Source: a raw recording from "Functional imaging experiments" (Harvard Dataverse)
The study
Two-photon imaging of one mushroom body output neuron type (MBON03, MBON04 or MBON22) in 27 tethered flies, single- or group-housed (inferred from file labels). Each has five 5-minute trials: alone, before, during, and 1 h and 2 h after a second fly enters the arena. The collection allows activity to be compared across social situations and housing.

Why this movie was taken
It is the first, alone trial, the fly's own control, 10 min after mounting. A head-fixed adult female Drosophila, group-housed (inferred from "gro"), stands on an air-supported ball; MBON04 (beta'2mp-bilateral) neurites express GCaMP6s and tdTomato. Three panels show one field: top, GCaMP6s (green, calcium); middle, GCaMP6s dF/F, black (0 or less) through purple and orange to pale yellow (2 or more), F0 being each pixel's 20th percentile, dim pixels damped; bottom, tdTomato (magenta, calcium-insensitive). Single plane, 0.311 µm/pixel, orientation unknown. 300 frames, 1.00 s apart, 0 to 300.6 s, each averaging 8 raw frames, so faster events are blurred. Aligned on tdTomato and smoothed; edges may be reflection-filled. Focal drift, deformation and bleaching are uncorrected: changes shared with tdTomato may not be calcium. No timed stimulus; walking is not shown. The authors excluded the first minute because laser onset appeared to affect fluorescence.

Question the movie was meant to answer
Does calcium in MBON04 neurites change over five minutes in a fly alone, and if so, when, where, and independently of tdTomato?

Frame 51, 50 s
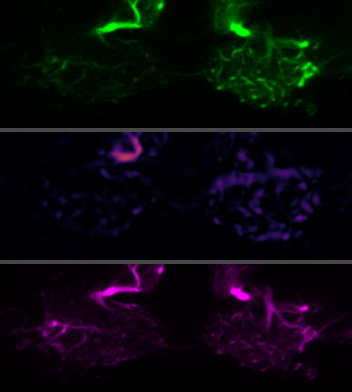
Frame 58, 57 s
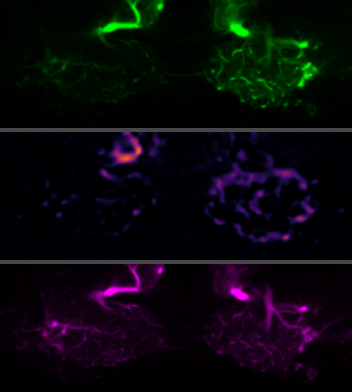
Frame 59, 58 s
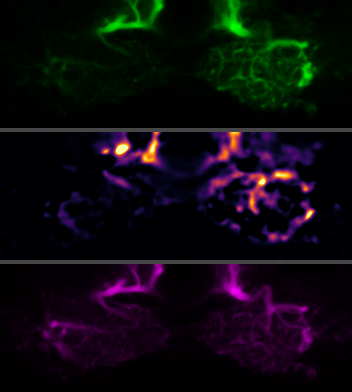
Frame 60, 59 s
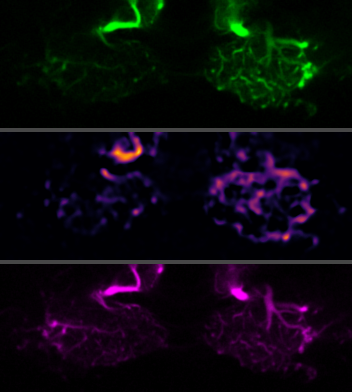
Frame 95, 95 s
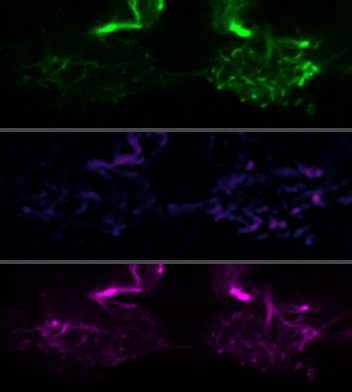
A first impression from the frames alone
Repeated bilateral calcium rises in a fly alone, separable from focus. Seen: near 35, 142, 196, 225, 249, 269 and 281 s GCaMP6s rises in both meshworks, while tdTomato changes much less at times with nearly the same branches in focus (notes: 14% and 19% at 196 s against 182 s, tdTomato unchanged). Most neurites rise together, unlike the brain jolts, which raise some and lower others. Inference: shared Kenyon-cell drive, a state or movement signal, or activity of bilateral cells reaching both sides. This bears directly on the movie's question and sets the fluctuation level that any social effect must exceed.

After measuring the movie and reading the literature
A lone fly's memory-output neurons fluctuate bilaterally
In one fly left alone, the calcium signal in the branches of one type of memory-output neuron goes up and down together on the left and right sides of the brain, and this shared fluctuation remains when only frames at matching focus are compared.

The tests that could not be run come first: there is no calcium-insensitive green control, no depth stack, no treadmill trace and no second fly. The cause of the synchrony is therefore untested, and everything below concerns one animal.

MBON04 carries mushroom body output to both hemispheres, and this movie asks what it does when a fly is alone. The difficulty is focus. The brain jolts and drifts, and the shape of the tdTomato image accounts for as much as 59% (left) and 76% (right) of green variance (an upper bound).

Something remains once focus is matched. I compared each frame with the frames whose tdTomato image was most similar, matching left and right separately and with separate reference frames, so that neither side could lend the other its noise. GCaMP6s still varied by about 8% on the left and 5% on the right, tdTomato by about 2%. The sides were correlated (r = 0.45) beyond all 210 time-shifted controls. Matching on the opposite side's tdTomato, or keeping only stable frames, gave 0.48 and 0.61. Six of the reader's six times after the discarded first minute pass; five of six do with opposite-side matching. Frame 35 does not count. At these times 81-100% of small blocks brightened, against 20-50% at two jolts, as the reader said.

One part of the finding must be narrowed. Joint falls are as frequent as joint rises (20 against 16 frames) and the signal is not skewed. This is a shared two-way fluctuation, not a demonstrated train of discrete events. The trunk cannot be judged, being at the display ceiling.

Could processing have made it? Averaging eight raw frames mixes planes during movement, yet the result survives in stable frames. Rigid alignment moves both channels equally. The dF/F panel and its baseline were not used. A single plane cannot exclude depth effects that tdTomato fails to report.

The same fly shows it in four of four later trials (r 0.57-0.72), so it is not particular to being alone; in some of these, one-sided frames occur too.

Calcium is much the best reading. Why both sides? Aso and colleagues describe dense bilateral axons for this very cell type, so one active cell could brighten both meshworks. Common Kenyon-cell, dopaminergic or movement drive remains possible; walking engages much of the fly brain, but image motion did not track the signal here.

What is new is small: a focus-matched size for MBON04's bilateral baseline fluctuation in one fly, before a companion arrives. I did not find the source paper, which may already plot it. Joining these traces to the deposited treadmill records, and labelling one MBON04 cell at a time, would decide the cause.

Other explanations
1. Focus or brain motion. Large in the raw dF/F: tdTomato shape explains 59% and 76% of green variance (R2, in-sample upper bound). As sole cause of the residual about 6%: it survives own-side, held-out and stable-frame matching with tdTomato SD near 2%. A depth error seen by green but not red, or differing between fine neurites, is not excluded.
2. Laser, gain or background: tdTomato would move with laser power; dark-region green correlates 0.10 with the left residual. About 1%.
3. Laser-onset transient: explains the first ~20 s and casts doubt on frame 35, not on frames 142-281.
4. Common Kenyon-cell, dopamine, state or movement drive to both cells: about 50%, compatible with shared arbors. Treadmill data were not available. Image motion, a poor proxy, gave r = -0.16 (null -0.20 to 0.21); in the 1 h movie -0.21, just outside its null.
5. Off-target labelled neurons: not testable, about 10%.

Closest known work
Nearest: PMC4273437 (Aso 2014; opened passages). Same neuron type: sparse dendrites in beta'2mp, dense bilateral axons. Anatomy, no activity in the passages read; it predicts bilateral co-activity. Left as new: the measured, focus-matched spontaneous fluctuation in one fly.
PMC10168698 (Aimon 2023; opened passages): walk-correlated activity over the fly brain, with mirrored components; no MBON04 result in passages read.
PMC12889419 (larval mushroom body laterality; opened passages): input neurons respond symmetrically to one-sided odour while some output neurons keep the side; different stage, stimulus and cells.
PMC4416108 (Owald 2015; abstract only): odour responses and learning in related M4/6 neurons.
PMC7582864 (social attraction, gamma lobe; opened): no match for MBON, calcium, GCaMP or two-photon.

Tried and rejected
Regression of green on tdTomato principal components: residual left-right r = 0.48, 0.53; support only. Its blocked cross-validated residuals are larger, so it partly overfits, and it removes any calcium coupled to movement. Its slow (>30 s) component is not shared in the main movie (-0.03), unlike the fast one (0.63).
Right green correlates with held-out right tdTomato (0.46) and in matched frames (0.54): some shared focus, sampling or bleed-through remains, but tdTomato variation is several times smaller.
Shared-reference matching (r = 0.58) replaced as main test by separate references (0.45).
One-sided frames: 1 in the main movie, but 11, 4 and 8 in the during, 1 h and 2 h movies, so the sides are not perfectly locked.
Trunk comparison (display ceiling), image motion as walking proxy, and comparison of counts across social epochs (one fly, different planes) were not used.

